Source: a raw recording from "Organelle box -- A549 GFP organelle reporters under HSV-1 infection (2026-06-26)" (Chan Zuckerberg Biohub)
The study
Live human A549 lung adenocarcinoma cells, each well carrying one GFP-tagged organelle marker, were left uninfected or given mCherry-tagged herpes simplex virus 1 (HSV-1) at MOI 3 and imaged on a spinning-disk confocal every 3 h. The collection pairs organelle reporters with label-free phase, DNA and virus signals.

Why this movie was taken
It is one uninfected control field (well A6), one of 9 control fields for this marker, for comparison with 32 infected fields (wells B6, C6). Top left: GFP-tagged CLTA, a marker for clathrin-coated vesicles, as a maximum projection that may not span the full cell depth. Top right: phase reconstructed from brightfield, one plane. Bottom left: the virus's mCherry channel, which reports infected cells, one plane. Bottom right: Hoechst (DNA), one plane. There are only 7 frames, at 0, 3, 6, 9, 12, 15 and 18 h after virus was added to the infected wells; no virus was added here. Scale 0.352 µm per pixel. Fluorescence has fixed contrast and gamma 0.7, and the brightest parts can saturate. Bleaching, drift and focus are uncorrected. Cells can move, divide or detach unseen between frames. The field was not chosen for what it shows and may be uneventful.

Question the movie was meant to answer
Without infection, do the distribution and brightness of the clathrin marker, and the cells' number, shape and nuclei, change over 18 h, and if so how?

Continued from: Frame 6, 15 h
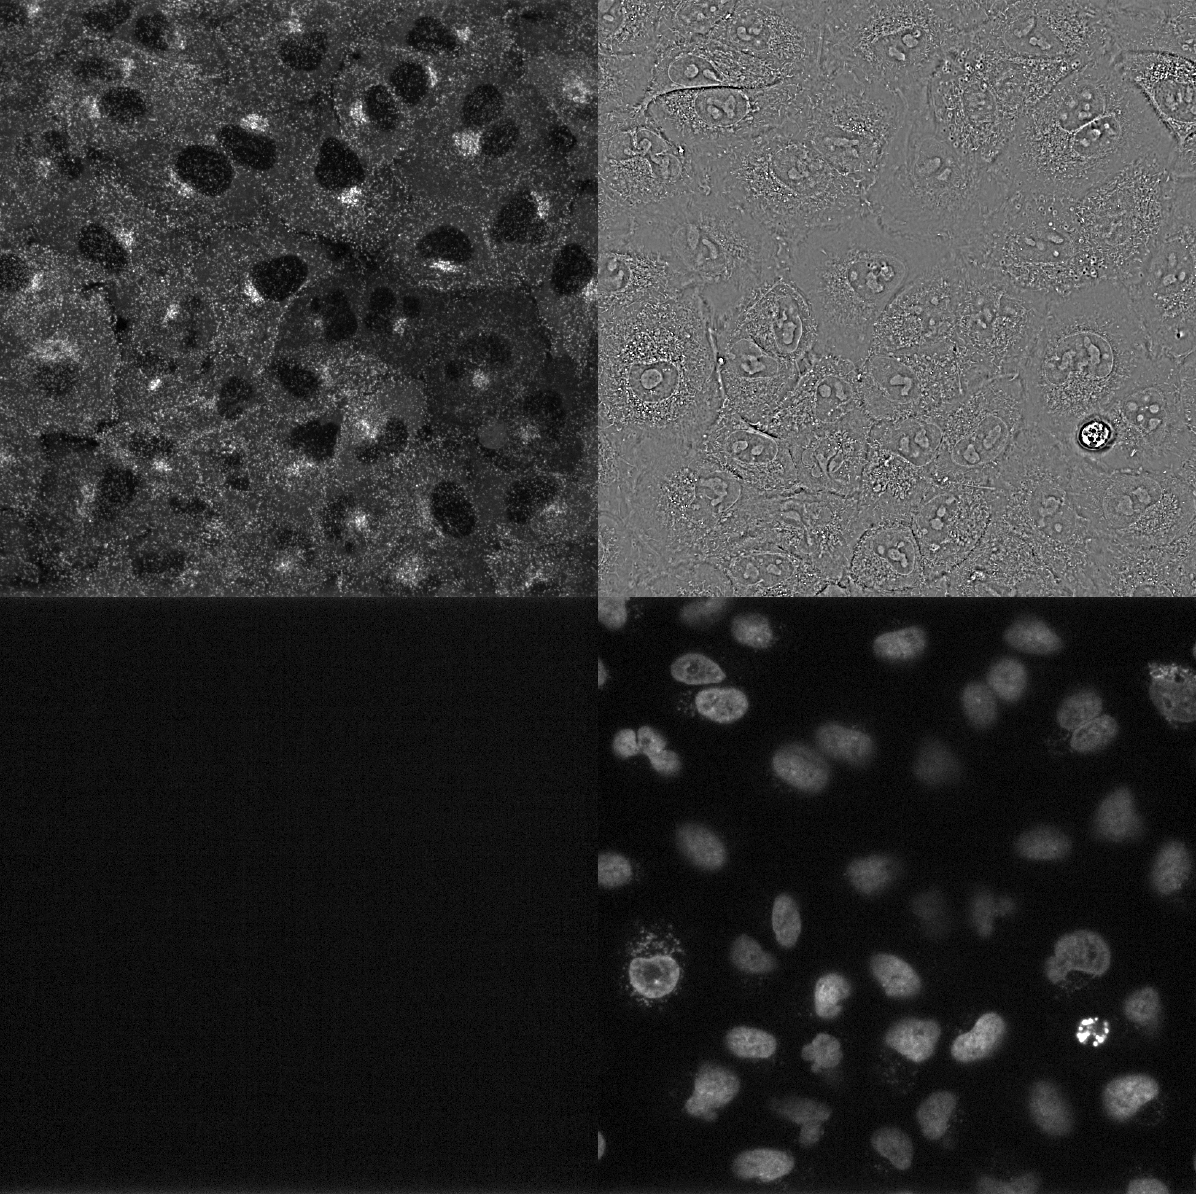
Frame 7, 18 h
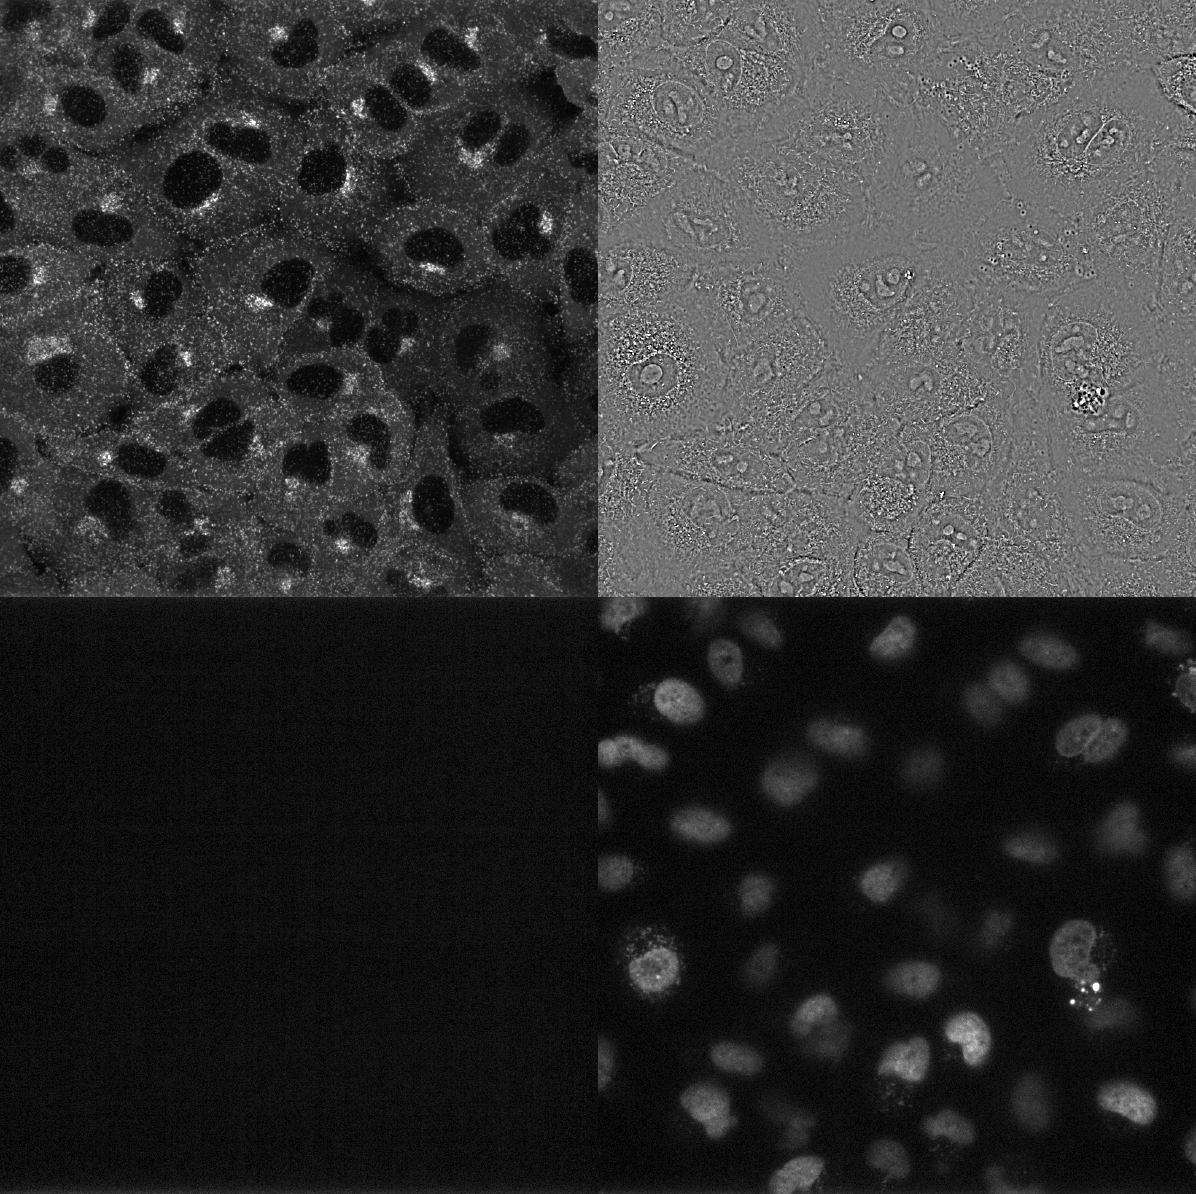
The apoptotic corpse is breaking down: its compact, refractile sphere has become a loose granular cluster, its bright DNA fragments are fewer and more dispersed, and its smooth CLTA disc has faded into the surroundings. The cluster touches the indented right-hand nucleus and another nucleus just below. A neighbour has probably engulfed it and begun degrading it, which partly revives my carrying idea, but spontaneous rupture is also possible.

The sheet has otherwise settled, with no clear mitotic figures. The central daughters keep multilobed nuclear voids in CLTA, so their abnormal nuclei have persisted since division, supporting missegregation.

CLTA still forms juxtanuclear clusters and scattered puncta. Its nuclear voids are cleaner and its haze about 10% lower than at 15 h, but the haze is close to that at 12 h and slightly above that at 0 h. A different sampled depth could cause this swing, so coat loss is not shown.

Over 18 h without virus, cells spread, divided and occasionally died while interphase CLTA organisation endured. Lobed nuclei, rim-enriched chromatin and transient CLTA dispersal are therefore not specific to HSV-1. mCherry remains absent.

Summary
Uninfected A549 cells kept clathrin traffic running while they spread, moved, divided and occasionally died. CLTA marked juxtanuclear clusters, probably trans-Golgi and endosomal coats, plus scattered puncta and a cytosolic haze. From 0 to 6 h the islands spread into open surface, and by 9 h the sheet was nearly continuous. Probable divisions occurred in every interval to 15 h, and the spindle-shaped cell that rounded at 3 h was probably one of them. Two mitotic cells at 12 h had lost their nuclear voids and compact CLTA clusters and carried CLTA on spindle fibres or asters; by 15 h, nuclei in their places were again excluding CLTA, and both central daughters had small clusters. Clathrin therefore probably moved in part to the spindle for mitosis and regained its interphase layout afterwards. A cell had probably died by apoptosis by 3 h; its compact corpse, still holding smooth dim CLTA, persisted to 15 h and was loose, fragmented and without distinct CLTA beside neighbouring nuclei at 18 h. The cells ended as a crowded sheet with no clear mitosis and no mCherry signal.

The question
The movie answers this partly. Visible nuclei rose from about 31 at 0 h to about 49 at 18 h, through division and perhaps immigration. Bare surface fell from about a third of the field or more to about 5% at 6 h and almost none from 9 h. Cells changed from separated and sometimes spindle-shaped (0 h) to flattened and contiguous (9–18 h). Most nuclei stayed oval, but lobed and indented ones persisted or appeared (9, 15, 18 h). CLTA kept its interphase layout throughout, apart from mitotic redistribution at 3 and 12 h. Its haze over cells varied by less than about 20% with no steady fall, ending slightly above its 0 h value, while its brightest clusters dimmed by about 15%. Two other fields of this well behaved similarly. Bleaching, focus and sampled depth prevent a claim about protein level; Hoechst fell by about half, probably for such reasons. One field with 3 h gaps cannot give rates or represent all controls.

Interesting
1. The upper-right nuclei, separated by a border with two CLTA clusters at 9 h, press together from 12 to 18 h around one apparent cluster. The cell may have become binucleate after late failure of cytokinesis. Confidence is moderate; a membrane dye with z-stacks and faster imaging would test it.

2. Hoechst-positive specks surround the large left-hand cell's nucleus from 0 to 18 h, and later appear near other nuclei. They could be dye held in lysosomes, mitochondrial DNA, ingested DNA or mycoplasma. The specks are clear, their identity is not; LysoTracker, TFAM staining, DNase-treated controls and mycoplasma PCR would separate these.

3. The central daughters stay lobed after the scattered chromosomes and paired CLTA asters at 12 h, suggesting missegregation. Confidence is moderate; H2B imaging every few minutes, with and without Hoechst and at varied light dose, would test this and phototoxicity. Strong light alone can delay chromosome alignment in other cells (PMC10620154). A lobed left-edge nucleus already present at 0 h, and several multilobed nuclei at 0 h in another field of this well, suggest background instability.

